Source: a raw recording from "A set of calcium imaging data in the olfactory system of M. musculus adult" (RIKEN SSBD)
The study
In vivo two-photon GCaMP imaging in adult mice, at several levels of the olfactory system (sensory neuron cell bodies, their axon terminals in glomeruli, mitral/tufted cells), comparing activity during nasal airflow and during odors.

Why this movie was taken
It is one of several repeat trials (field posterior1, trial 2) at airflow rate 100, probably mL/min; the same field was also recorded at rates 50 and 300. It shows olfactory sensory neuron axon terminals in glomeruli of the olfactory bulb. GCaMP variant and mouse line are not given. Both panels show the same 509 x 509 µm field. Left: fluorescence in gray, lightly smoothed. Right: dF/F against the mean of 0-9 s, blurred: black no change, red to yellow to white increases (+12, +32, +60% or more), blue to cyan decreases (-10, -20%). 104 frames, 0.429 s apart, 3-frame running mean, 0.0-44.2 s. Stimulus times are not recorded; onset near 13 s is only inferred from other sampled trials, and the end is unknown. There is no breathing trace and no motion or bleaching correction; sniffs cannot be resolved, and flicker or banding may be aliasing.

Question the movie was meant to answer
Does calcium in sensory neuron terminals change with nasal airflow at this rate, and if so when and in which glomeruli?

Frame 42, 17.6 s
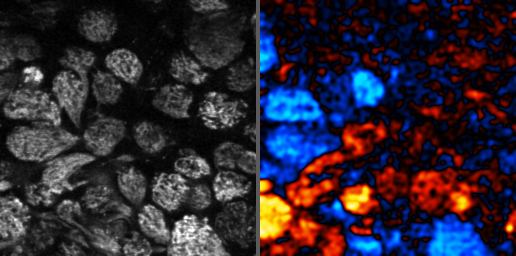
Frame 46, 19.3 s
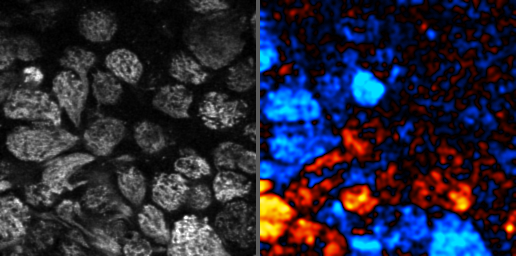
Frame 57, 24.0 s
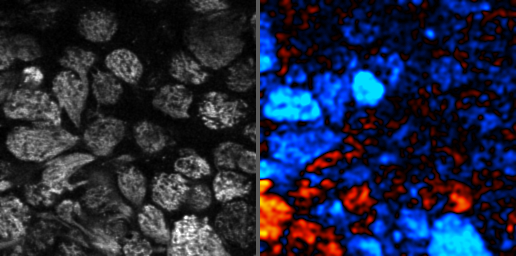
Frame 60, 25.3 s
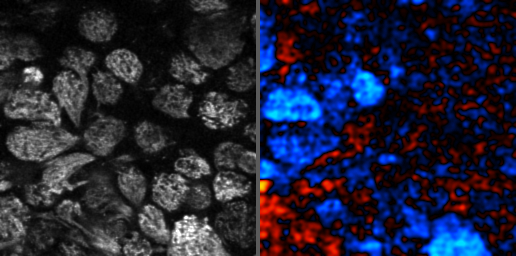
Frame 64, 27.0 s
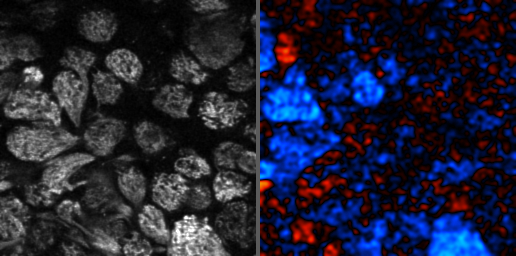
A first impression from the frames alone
Opposite calcium signs inside one glomerulus, with the same hollow layout during airflow and long after it. Frames at 17.6-23.6 s show the outer strip and lower lobe raised while the patch between them sits below rest. A similar hollow returns at 31-36 s, when there is no airflow-like response. The textbook expectation is that axons in one glomerulus share a receptor and respond together. Inference: the fan may hold two axon compartments, be two adjoining glomeruli seen as one, or surround a non-innervated gap that dips for other reasons. Recurrence under two conditions argues for fixed structure rather than noise.

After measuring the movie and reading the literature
A quiet, bright core inside a responding glomerulus
In one fan-shaped glomerulus of a mouse olfactory bulb, a bright inner band of sensory axons responds less to the start of nasal airflow than the rim does, in all six trials examined, but the reason, and whether it ever truly goes the opposite way, is not settled.

The deciding tests, a z-stack, a receptor label or an odor panel on this field, could not be run, so the cause is untested.

Axons in one mouse glomerulus normally share a receptor and should respond alike. The first reader saw a fan-shaped glomerulus whose rim brightened while its middle dropped below rest, and saw the same hollow later.

The uneven response is real. At airflow onset the bright inner core responds less than the rim strip in 6 of 6 movies, most weakly in 100_1. The core is not a hole: at rest it is brighter than the strip and about six times brighter than the gaps. At rate 300 its absolute change is 2.5 times smaller than the strip's.

The stronger claim needs narrowing. In this movie at 17.6-24 s the strip is up 9% and the core down 5%, and movement does not account for it. But simultaneous opposite signs appear in only 3 of 6 movies, one weakly, and in none of the three others that played no part in defining the core. The late hollow in this movie is at rest (+0.3%), and 100_1 lacks it. The layout also changes: the lobe fades while the base persists, and the two maps correlate 0.51.

Several results go against two separate axon groups. One shared time course carries 78% of the variance here and 98% at rate 300; the second component repeats poorly between trials. At rate 300 the core rises with the strip. During airflow the core's fine detail fades more than its mean, as a small focus change would give. The dip disappears or stays depending on which side is used as background. Other glomeruli in this field are as uneven.

For two groups: resting brightness divides the fan the same way. In 100_1 the strip's resting level is 1.5 times that of this movie, the core's only 1.13 times. The core trace also needs a falling component, like the suppressed upper neighbour, besides the strip's.

My inference, about 55%, is that the core is mostly a different set of axons, co-innervating, passing, or from an abutting glomerulus. Same-receptor axons in a bundle with little calcium entry (20%) and optical causes (25%) remain. Smoothing could blur the contrast but should not create a bright, low-gain band.

Mixed mouse glomeruli are already known: 4.8% were heterogeneous in mice expressing GCaMP3 in sensory neurons (PMC6265328). What is left as new is at most one example under airflow; suppressed and excited axons sharing it gets 13%. The source paper was not found or read.

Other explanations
1. Same-receptor axons, the core being an incoming bundle with less calcium entry, about 20%. For: it points towards a thin process that also responds weakly (+11 to +17% at rate 300). Against: does not by itself give a dip. Not tested.

2. Optical or blood-flow cause, about 25% as the main cause, and a live explanation for the dip alone. For: drift starts at onset in all six movies; in the five movies at 50 or 100, core detail falls more than its mean at 17.6-21 s (slopes 0.81-0.93, means 0.91-0.98), and the bright half of the core falls more than the dim half; the left gap falls by 0.016 units against 0.021 in the core. Against: the dim half also falls in four of those five movies; in 100_2 the right and top gaps do not fall; the low gain at rate 300 is too large.

3. Gap or vessel: rejected in this plane, the core is brighter than the strip.

4. Noise: rejected for the uneven response; maps repeat (r 0.79 and 0.89 between 100_2 and 100_3, 100_4). Late maps of 100_1 do not match the others well.

5. Two abutting glomeruli: a form of the best explanation. The lobe is a candidate separate unit (100_1 at 17.6-24 s: lobe +13%, strip -0.6%).

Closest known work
PMC6265328 (opened, passages), the nearest: functionally distinct microdomains within single mouse glomeruli by two-photon imaging. Heterogeneous glomeruli were 4.8% in OMP+/- spH mice and 4.8% in mice expressing GCaMP3 in sensory neurons, 24.7% in OMP-null mice, where receptor-specific labelling showed mixed innervation. Differs: odor panels not airflow, domains identified by tuning. Left as new: at most one example under airflow.

PMC8270923 (opened, passages): two axon activity patterns within single glomeruli. Differs: Xenopus larvae, odor stimuli, a different dye.

PMC7335155 (opened, passages): mouse sensory axon terminals; notes that glomerular averages overlook heterogeneity and that inhibitory responses are more easily detected in glomeruli. Differs: I found no within-glomerulus maps in the passages read.

PMC13116878 (opened, passages): glomerulus-specific basal activity partly driven by airflow. Differs: between glomeruli, not within.

PMC2645502 (abstract only): necklace glomeruli with heterogeneous innervation. Differs: a specialised subsystem.

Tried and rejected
Rigid drift as the cause: gradient regression and +/-0.3 px shifts do not remove the pattern.

A unique degree of heterogeneity: rejected. Repeatable within-glomerulus spread is 0.079 in the fan, 0.199 and 0.092 in two other responders (automatic outlines may merge neighbours).

A simple background explanation: unresolved. Subtracting the left gap brings the low-response cluster in 100_2 from -2.9% to +2.1%; subtracting the right gap leaves the core at -5.3%.

Focus change: tested by detail contrast. It came out partly against a clean dip, and does not settle it.

Display processing: smoothing and a 3-frame average can blur neighbours together and lower the core-rim contrast, or lend the core part of the strip's signal; they should not create a bright low-gain band. Clipping is negligible. One optical plane cannot show what lies above or below.

